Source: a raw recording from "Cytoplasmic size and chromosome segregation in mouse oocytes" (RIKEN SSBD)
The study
Mouse oocytes have an unusually large cytoplasm and a spindle without centrosomes. The authors artificially halve or double the cytoplasm, film controls alongside, and examine the spindle, the chromosomes and anaphase entry in meiosis I.

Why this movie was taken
It is one of many recordings collected to compare oocytes of different cytoplasmic size. Whether this oocyte is halved, doubled or control was not recorded, nor was its stage at the first frame. Left panel: confocal fluorescence, a maximum projection of 11 planes 4 µm apart, so depth is lost. The archive names no markers: green (EGFP channel) is probably spindle microtubules and magenta (mCherry channel) probably chromosomes, both inferred. Right panel: transmitted light, middle plane only. 199 frames about 5.03 min apart, 0 to 995 min; 0.119 µm per pixel, field 53 µm, so a whole cell may not fit. Jumps of the whole field are probably the microscope re-centring, and a neighbouring cell may come into view. Images are smoothed, gamma 0.8, with one fixed contrast per channel; bleaching is uncorrected. 25 frames are missing and black. It was not chosen for what it shows and may be uneventful.

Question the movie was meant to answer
How do the spindle and chromosomes behave over time in meiosis I, and does this depend on cytoplasmic size?

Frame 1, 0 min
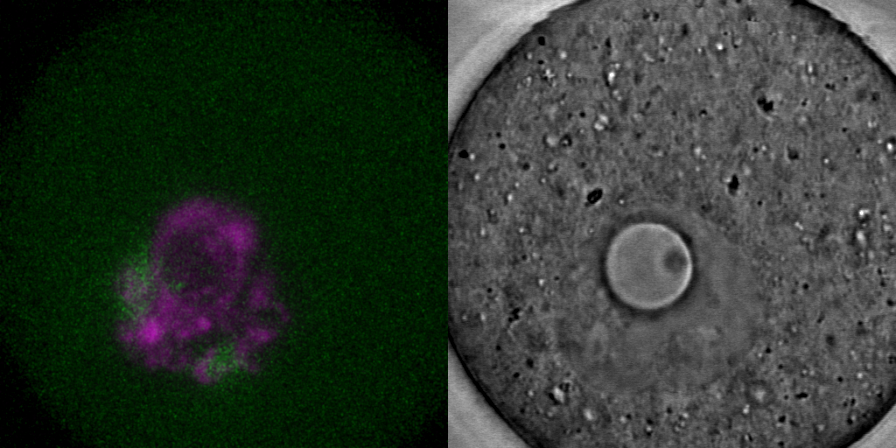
This is a mouse oocyte in meiosis I. It normally rests in prophase with an intact nucleus, the germinal vesicle. When Cdk1 activates, the envelope breaks down, the chromosomes condense, and microtubules grow from many acentriolar organizing centres (MTOCs) and around the chromosomes. They gather into a ball that becomes bipolar, the spindle moves to the cortex, and anaphase sends half of the chromosomes into a polar body. The experiment asks whether cytoplasmic volume, which sets the supply and dilution of spindle and checkpoint factors, alters this sequence.

Here the oocyte probably still has its germinal vesicle, at or shortly before breakdown. The nucleolus is round and compact, about 10 µm across, within a nuclear region that excludes organelles. The outline of that region is soft, but this may only mean that the single focal plane misses the nuclear edge. The presumed chromatin label rims the nucleolus and forms clumps on one side of it, suggesting early condensation. Presumed microtubules are concentrated in two patches beside the chromatin, probably MTOCs with their first asters; no spindle exists yet. The curvature of the cell edge suggests a diameter near 60 µm, below the roughly 75–80 µm usual for a full-grown oocyte. That would fit a halved cell, but one cropped field cannot establish it.

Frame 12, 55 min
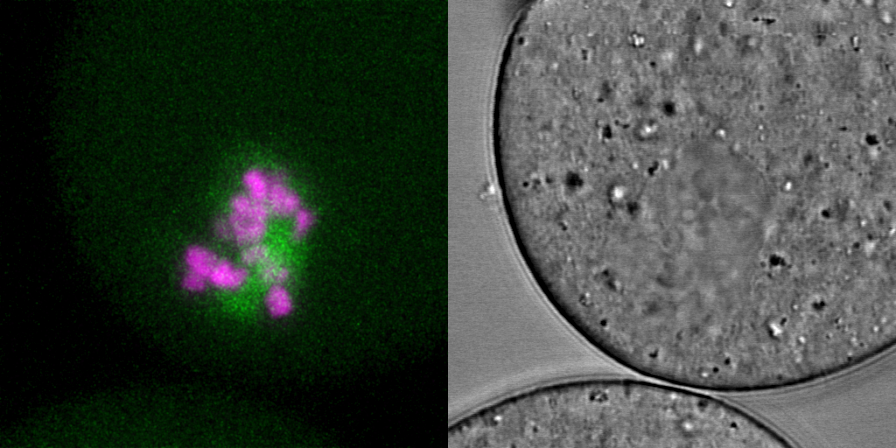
The oocyte has broken down its germinal vesicle and begun building a spindle. The nucleus still has a visible outline and an intact nucleolus at 20 min, but both are gone by 25 min, so breakdown fell between 20 and 25 min. An organelle-poor area persists where the nucleus was, as cytoplasm has only partly mixed in.

The chromatin, a diffuse network around the nucleolus until 20 min, condenses into bright thick strands by 25 min, clumps by 30 min and more separate bodies by 35 min, presumably bivalents, many still overlapping in projection. Cdk1 and condensin probably drive this.

Presumed microtubules stay sparse at first, then increase sharply between 35 and 55 min, filling the space among the chromosomes. Known drivers are MTOCs and Ran-GTP made at chromatin. The array has no clear poles, and the chromosomes are not aligned.

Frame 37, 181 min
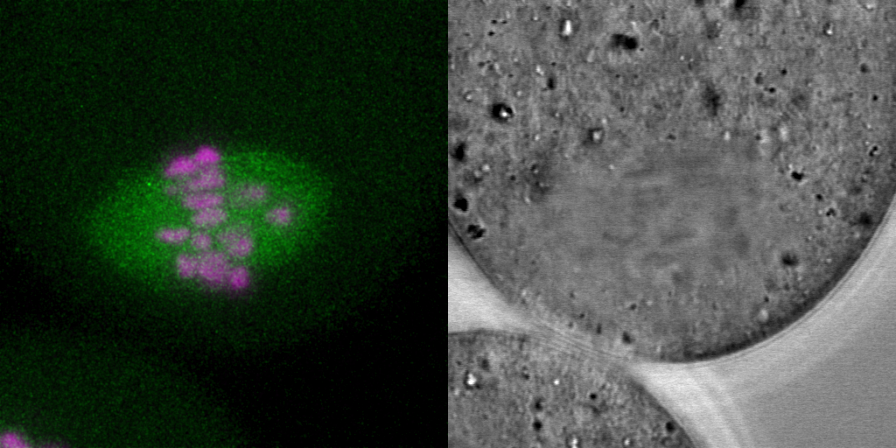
The oocyte has turned its disordered microtubule mass into a bipolar spindle and is now in prometaphase, drawing its chromosomes toward the equator. The array is already elongating at 65 min, roughly 40 min after envelope breakdown, and reaches its greatest length, about 30 µm, by 80–96 min while still slender. It then widens, and by 181 min it is a broader barrel about 28 µm long. In mouse oocytes, kinesin-5 drives the elongation as MTOCs sort to opposite poles; the later broadening would fit microtubules being gathered around chromosomes as they move inward.

Elongation precedes alignment: at 80–96 min chromosomes are scattered along the whole spindle, some at its edges near the ends. By 121–141 min most have moved inward, several stretched parallel to the axis, as expected for bivalents under kinetochore tension. The outlying ones join by 161 min. At 181 min most form a loose equatorial band, but a few remain toward one pole, so congression is incomplete.

The spindle is off-centre but has not clearly approached the cortex. Its axis turns between 141 and 161 min, although rotation of the whole oocyte could explain that.

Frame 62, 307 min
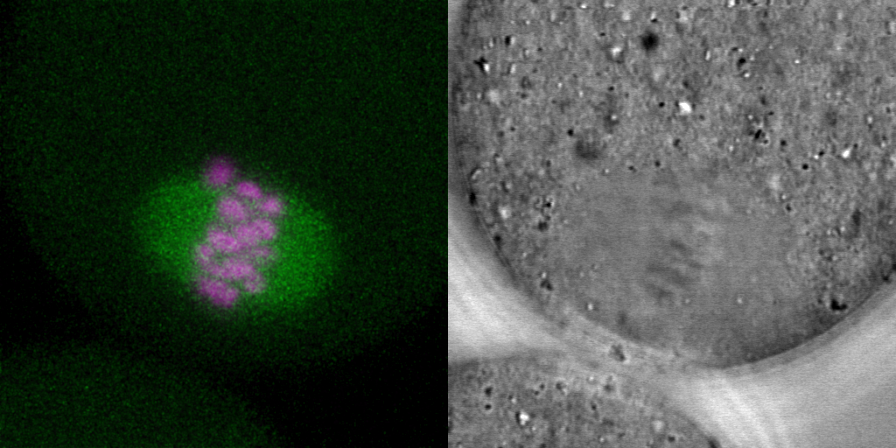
The oocyte has largely finished congression and brought its chromosomes into a compact equatorial plate, reaching late prometaphase or early metaphase I. The approach is not steady: at 201 min the chromosomes are more dispersed than at 181 min, and one still sits toward a pole at 221 min. By 266 min none remains there, and several bivalents are stretched along the spindle axis, suggesting that opposing microtubules pull their homologues. Underneath, Aurora kinases probably release faulty attachments until bi-oriented ones persist, as known from other mouse oocytes. At 307 min one chromosome still lies at the spindle's outer edge, beside the plate.

The spindle is now about 24 µm long, down from 28 µm, though tilt in the projection could contribute. Its axis turns markedly by 266 min and partly back by 307 min, without clear migration to the cortex; whole-cell rotation remains possible. Roughly 280 min after envelope breakdown the homologues are still together, so cohesin presumably remains intact, with the anaphase-promoting complex (APC/C) not yet fully active.

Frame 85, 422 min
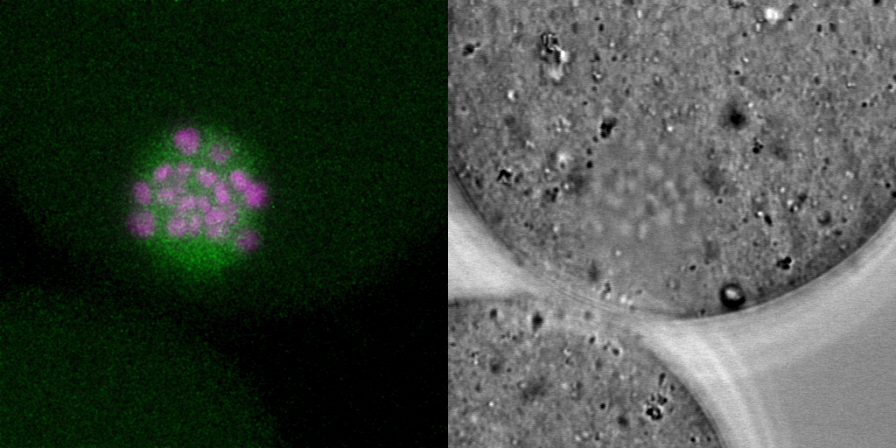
The oocyte holds in late prometaphase or metaphase I while its spindle swings from side-on to nearly end-on. The chromosomes seem to spread out by 422 min, but this is probably the equatorial plate turning to face us. At 327–347 min the bivalents are still stretched rods in a band across a spindle about 25 µm long. From 382 min the projected spindle shortens, and by 422 min the bivalents are round dots in transmitted light too, filling a disc about 16 µm wide with microtubules showing mainly on one side.

About 20 bodies can be counted, matching the mouse's 20 bivalents, and no two sets separate, so the homologues are probably still joined. The outlying chromosome of 307 min sits at the plate's edge by 327 min.

Whole-cell rotation or actin-driven spindle movement could cause the tilt; migration along the viewing axis would be hidden. About 395 min after envelope breakdown, without visible anaphase, the APC/C is probably still restrained, which is not unusually late for mouse oocytes.

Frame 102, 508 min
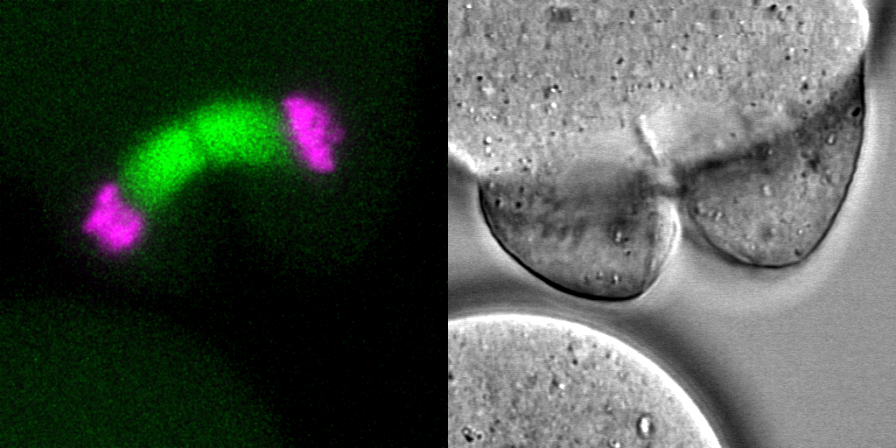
The oocyte has released its homologues, and cytokinesis is under way. By about 440 min, while the plate still faces us, the chromosomes lie nearer the cortex, their projected distance from it having fallen from about 14 to 10 µm; this is the first clear approach, although rolling could contribute. As the spindle swings side-on by 462 min, the bivalents re-form an equatorial band, confirming that the 422 min disc was a plate seen end-on. They are still together at 488 min, on a spindle lying nearly parallel to the cortex and a few micrometres from it. By 498 min two chromosome sets already sit about 21 µm apart, so anaphase began about 7.7–8 h after envelope breakdown, within the usual range; by 508 min they are about 25 µm apart. Presumably the APC/C destroyed securin and cyclin B, letting separase cleave arm cohesin.

The microtubules form a bright, arched central spindle between the sets, split by a thin dark line, probably the midzone overlap. There the cortex folds inward, plausibly through RhoA-driven actomyosin contraction, leaving a lobe around each set and probably bending the spindle. Two such protrusions are known in anaphase II, when a spindle starts parallel to the cortex (PMC8448345). Which set will enter the polar body, and how unequal the division will be, remains unclear.

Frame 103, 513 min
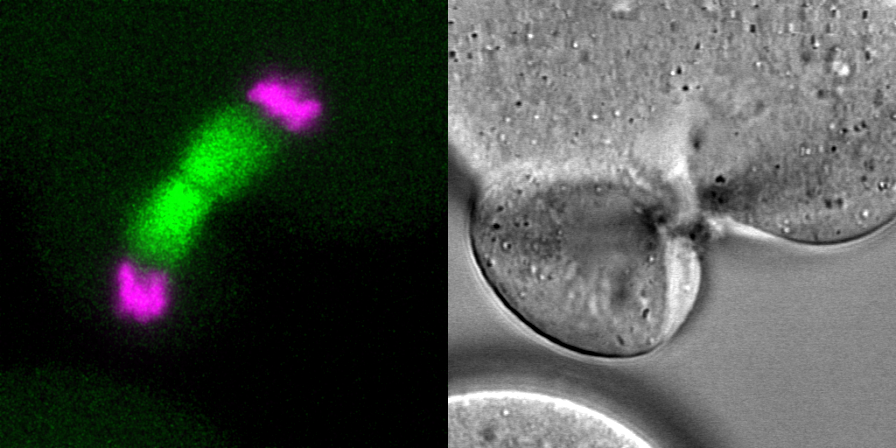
The oocyte is turning a nearly symmetric late anaphase into an unequal division. In only 5 min the spindle swings about 30° and loses most of its bend: one chromosome set now sits deep inside one lobe, while the other has moved into the main cytoplasm. The lobe beside that second set flattens back toward the oocyte outline. This answers the question left at 508 min: the remaining lobe is evidently becoming the polar body. It is about 27 by 21 µm in this plane, seemingly large, though volume is uncertain. Because the spindle turned relative to the lobes, whole-cell rotation alone cannot explain it.

A similar symmetry breaking is known from meiosis II, where uneven cortical contraction and cytoplasmic flow rotate a parallel spindle; probably something comparable acts here. The chromosome sets lie about 28 µm apart, up from 26, mostly through straightening rather than elongation. The furrow seems to be narrowing the central spindle at its midzone, but microtubules still cross it, so abscission is not complete.

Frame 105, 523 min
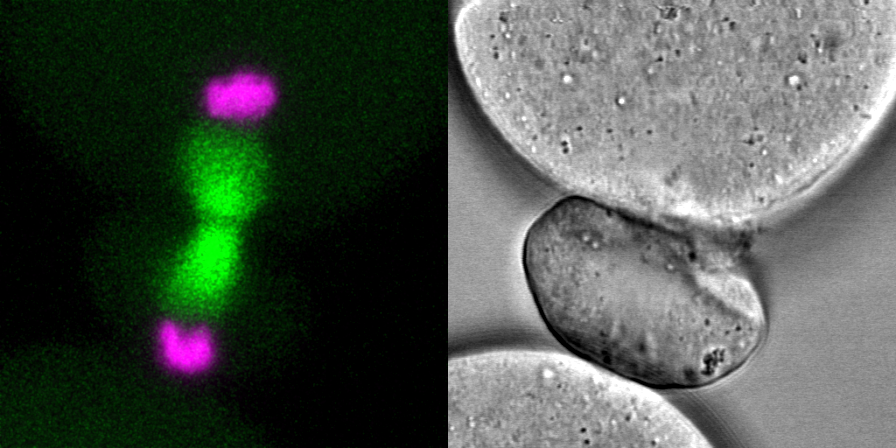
The oocyte is completing the separation of its polar body, with the spindle now nearly perpendicular to the division plane. Most of that turn comes after 518 min: the spindle swings about 25–30° while the oocyte–polar body boundary hardly changes direction. The axis therefore really moves relative to the cortex, probably pulled along by the contracting furrow and cytoplasmic flow.

The furrow has squeezed the central spindle into an hourglass, its waist narrowing by roughly a tenth to a fifth, to about 5 µm, at the boundary. Contractile-ring closure probably bundles the overlapping microtubules toward a midbody; they still cross, so the cells remain connected. The chromosome sets move from 28 to about 30.5 µm apart, a modest separation consistent with anaphase B sliding.

The oocyte rounds up, while the polar body flattens to about 31 by 18 µm, squeezed against the neighbouring cell. The oocyte's curvature fits a diameter of about 55–58 µm, little below the earlier 60 µm, as expected when only a small share of the cytoplasm has gone into the polar body. This again suggests a small cell without proving it was halved.

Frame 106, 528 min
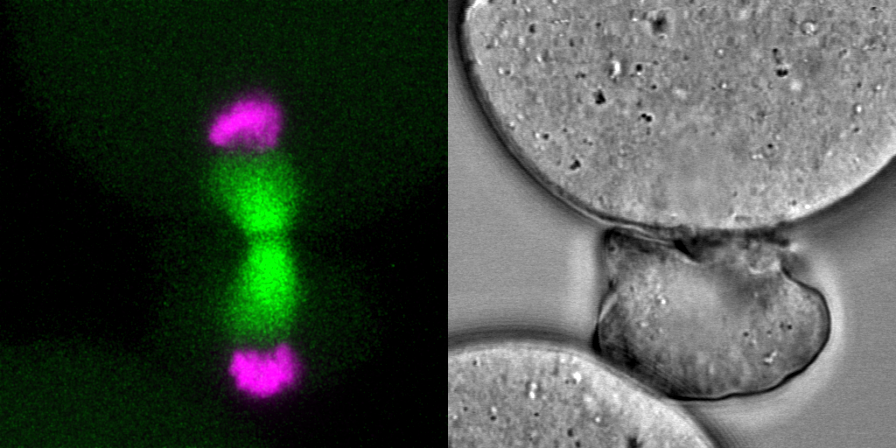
The oocyte and polar body are still joined by the central spindle, and the rapid spindle swing of the last frames has ended. The spindle turns another 15° or so, but the boundary between the cells turns the same way by nearly as much. Spindle and division plane therefore stay close to perpendicular, and most of this turn is probably the whole pair rolling: the polar body slides several micrometres along the neighbouring cell.

The half-spindles come into better line through a waist that is still narrowing slightly, now 4–5 µm wide and split by the thin dark midzone. The ring is plausibly still closing against tightly bundled microtubules. The oocyte edge looks almost closed in the middle plane, but microtubules still cross, so abscission is not complete.

The chromosome sets lie about 29.5 µm apart, no farther than before, suggesting that anaphase B sliding has paused or ended. The polar body rounds up to about 27 by 20 µm, with a ragged, pinched neck, as contact with its neighbour eases.

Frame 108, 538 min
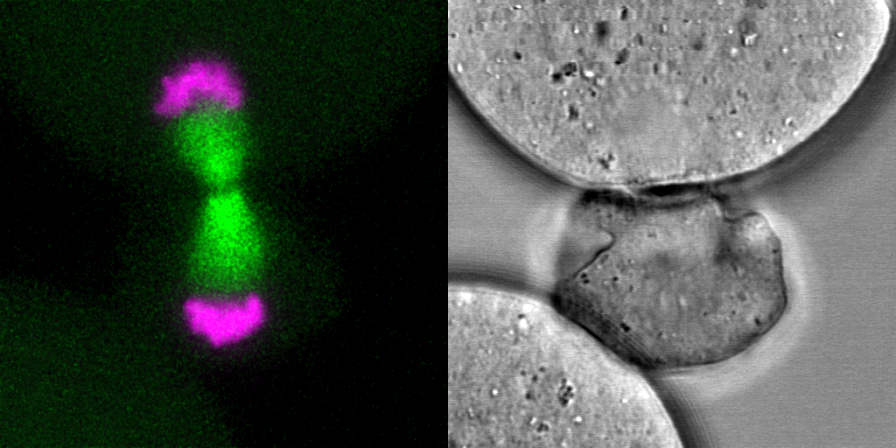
The oocyte has finished moving its chromosomes apart and is settling into telophase I, still joined to its polar body. The chromosome sets draw back from about 29.5 to 27.5 µm, which supports the idea that anaphase B had ended. The oocyte's set accounts for most of the return, moving toward the boundary. Loss of sliding force and shortening of its half-spindle, now narrower and dimmer than before while the polar body's half keeps its signal, would fit, though slight tilt could also contribute.

Both sets broaden from about 9 to 10–11 µm and curve around the spindle ends, their edges toward the midzone. The chromosomes may be relaxing as poleward pull weakens; they stay compact, with no sign of nuclei forming.

The midzone waist tightens further, to about 4 µm, as the ring probably compacts the bundle. Microtubules still cross it, so abscission remains incomplete. The polar body keeps its size, but its surface folds inward beside the neighbouring cell, suggesting slack membrane or uneven cortical contraction.

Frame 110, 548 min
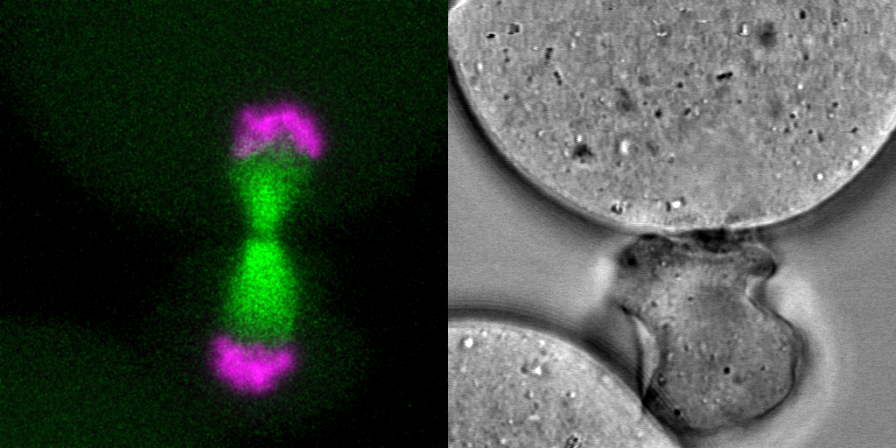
The oocyte stays in telophase I, still joined to its polar body, while the polar body's surface contracts unevenly. In 10 min it changes from a broad cell to a longer, narrower one, its maximum width falling from about 27 to 22 µm in this plane. The infolding beside the neighbouring cell shifts and a notch deepens on the opposite side, leaving a collar against the oocyte. That side touches no neighbour, so compression alone cannot explain the notch. Local actomyosin contraction of a slack cortex probably does, though a change of focal level may exaggerate it.

The central spindle still crosses the boundary through a waist near 4 µm, so abscission has not happened. The oocyte's half is slimming into a narrower, fainter column while the polar-body half stays broad and bright, probably because microtubules are being lost or bundled faster on the oocyte side. The chromosome sets remain about 28 µm apart and compact, with the oocyte's set arched, supporting the view that anaphase B has ended.

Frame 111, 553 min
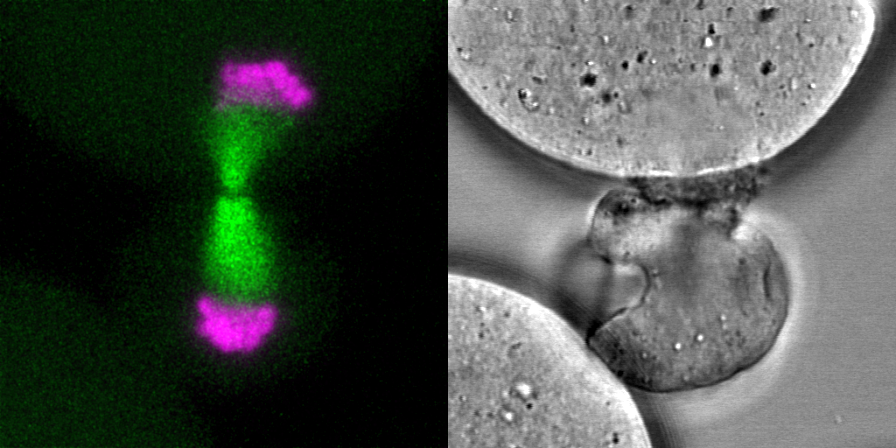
The oocyte is compacting the bundle that still joins it to the polar body, while the polar body's cortex goes on changing shape. At the waist, the microtubules narrow from nearly 4 to about 3 µm, most clearly on the oocyte side, and the dark midzone stands out more sharply. This suggests a midbody forming: known dense overlap proteins there can exclude label. The midzone, level with the oocyte's edge at 548 min, now lies 1–2 µm outside it, in the collar, as the oocyte rounds up. Microtubules still appear on both sides, and nothing shows abscission.

The polar body widens again to about 24 µm as its lower part spreads along the neighbouring cell. The infolding there becomes a rounded bay roughly 5 µm deep, while the opposite notch shifts toward the collar. Such quick reversals favour shifting actomyosin contraction over steady compression, though focus may contribute.

The chromosome sets stay compact, 28–29 µm apart; the oocyte's arch flattens, possibly through tilt.

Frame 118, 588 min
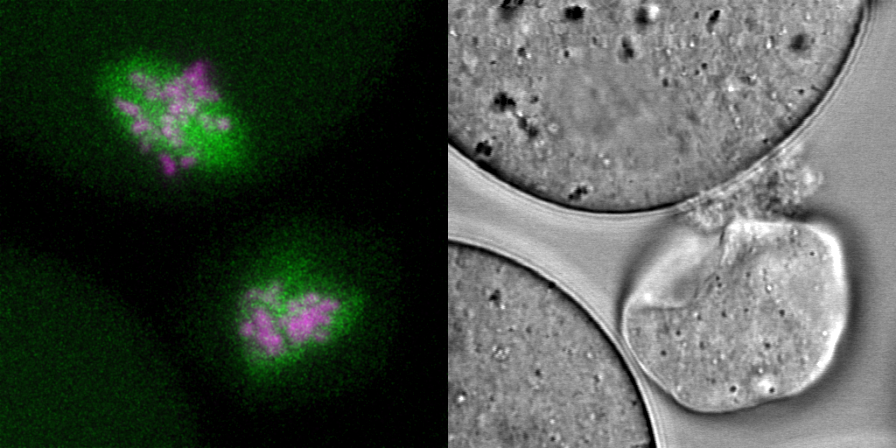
The oocyte has dismantled its meiosis I spindle and, without forming a nucleus, gone directly into building a meiosis II spindle. The bridge to the polar body narrows from about 3 to 2 µm by 563 min, is a fine thread near 1 µm at 573 min, and is gone by 578 min. Microtubule continuity has ended, although membrane abscission itself cannot be resolved.

The oocyte's half-spindle fades sharply by 573 min as its chromosome set swings aside and already begins to loosen into separate bodies, presumably dyads. Microtubules regrow among them from 578 min, and by 588 min they form an elongated array about 20 µm long with chromosomes still scattered. Rising Cdk1 and Mos–MAPK activity, known to prevent interphase here, probably drive this.

The polar body keeps its half-spindle longer: the cone is still clear at 573–578 min over a compact chromosome set. Its chromosomes loosen only by 583–588 min, within a broader, less organised array, so its cytoplasm probably shares the oocyte's state with a short delay. Its deep bay disappears by 563 min, supporting transient contractions. The ragged collar persists as a clump outside both cells, so part of it was probably not polar-body cortex.

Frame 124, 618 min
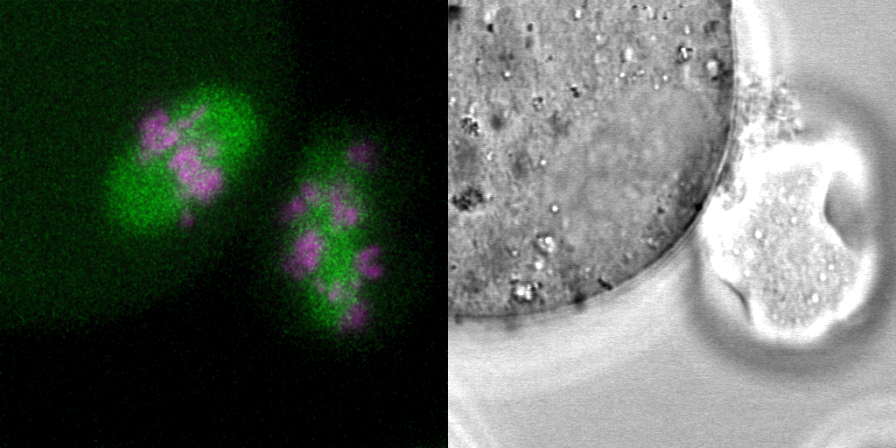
The oocyte has turned its early meiosis II array into a bipolar spindle and is gathering its chromosomes at the equator, while the polar body fails to align its own. The oocyte's spindle becomes a barrel about 22 µm long by 598 min, with chromosomes still dispersed. By 608 min they are mostly central, and at 613 min they form a tight band; one small body remains at the spindle edge at 618 min. This took about 35 min from the first loosening, versus hours in meiosis I, plausibly because the chromosomes were already condensed and Cdk1 activity recovers quickly.

The spindle turns about 75°; oocyte–polar-body rolling probably explains part, but the spindle also swings roughly parallel to the nearby cortex, as is usual in meiosis II.

In the polar body, chromosomes spread from a cluster along a fainter array about 25 µm long, many at its margins. Limiting spindle factors or poor pole organisation could explain this. Its surface still changes shape: a deep bay now faces away from the oocyte.

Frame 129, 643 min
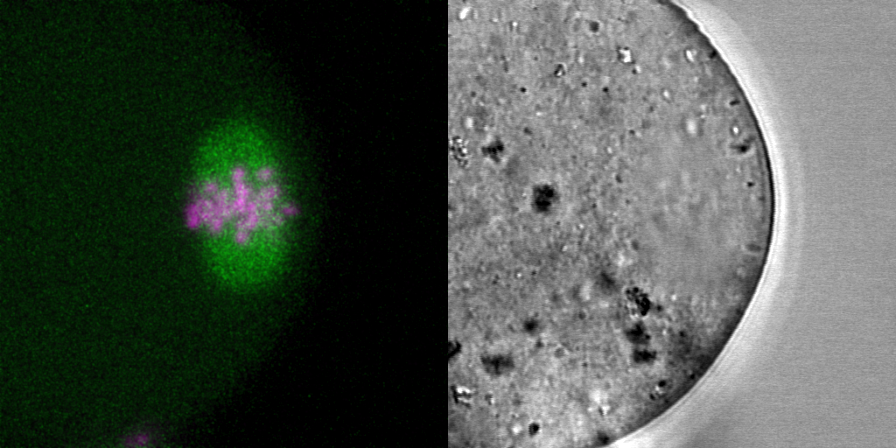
The oocyte holds its meiosis II chromosomes near the spindle equator, at or close to metaphase II, without anaphase. At 628 min they seem scattered over a disc on a shortened spindle, but at 633 min they form a band again, so this was probably the plate tilting in depth. A weaker change follows at 638 min. By 643 min the spindle is about 21 µm long, side-on and parallel to the cortex a few micrometres away, with a band still 8–9 µm deep. Residual tilt or incomplete alignment could explain that looseness. If arrest is being established, Emi2 restraining the APC/C would be the known mechanism.

The polar body's chromosomes stay dispersed through 633 min along a stretched, fainter array, strengthening the view that it cannot organise a plate. It then moves largely out of view, its projected separation from the spindle growing from about 20 to over 30 µm. Rolling of the pair probably contributes, but sliding of the polar body or spindle remains possible.

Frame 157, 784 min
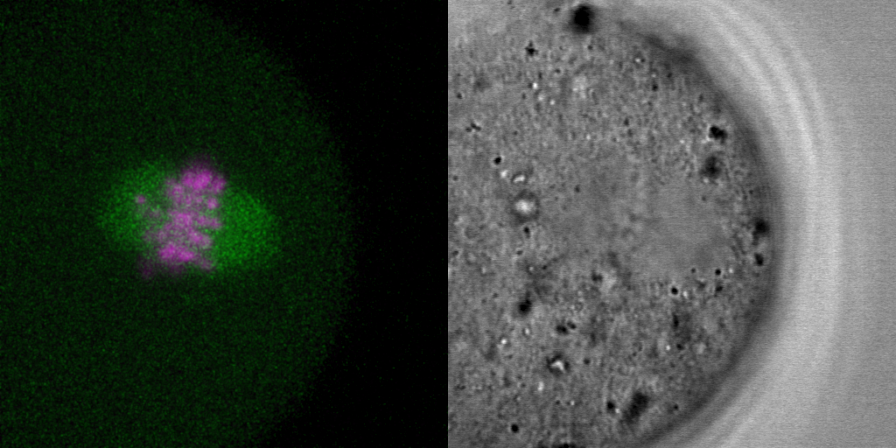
The oocyte holds its meiosis II spindle for another 140 min without anaphase, which supports the metaphase II arrest proposed at 643 min. The spindle stays bipolar and about 20–22 µm long when side-on, and its chromosomes remain an equatorial band without separating into two sets. In mouse eggs, Mos–MAPK and Emi2 keep the APC/C restrained until fertilisation, so centromeric cohesin probably still joins most sisters. Alignment is imperfect: small bodies lie about 6–9 µm off the plate from 648 to 684 min, up to three at once and on both sides at 653 min, one more strays at 744 min, and another sits toward a pole at 784 min. They are smaller and usually dimmer than the other chromosomes, so they may be poorly attached dyads or single chromatids.

The spindle's axis turns slowly, from parallel to the visible cortex at 668 min to oblique by 688 min. It is nearly end-on at about 719–734 min, when the plate faces us close to the cortex, and points toward the visible cortex at 784 min. The plate's projected distance from that edge grows from about 10 to 18 µm. Whole-cell rolling probably contributes, as organelles and cell edge also shift, and closer cortex may lie above or below; true detachment cannot be excluded. The presumed microtubule signal weakens, but bleaching prevents inferring disassembly.

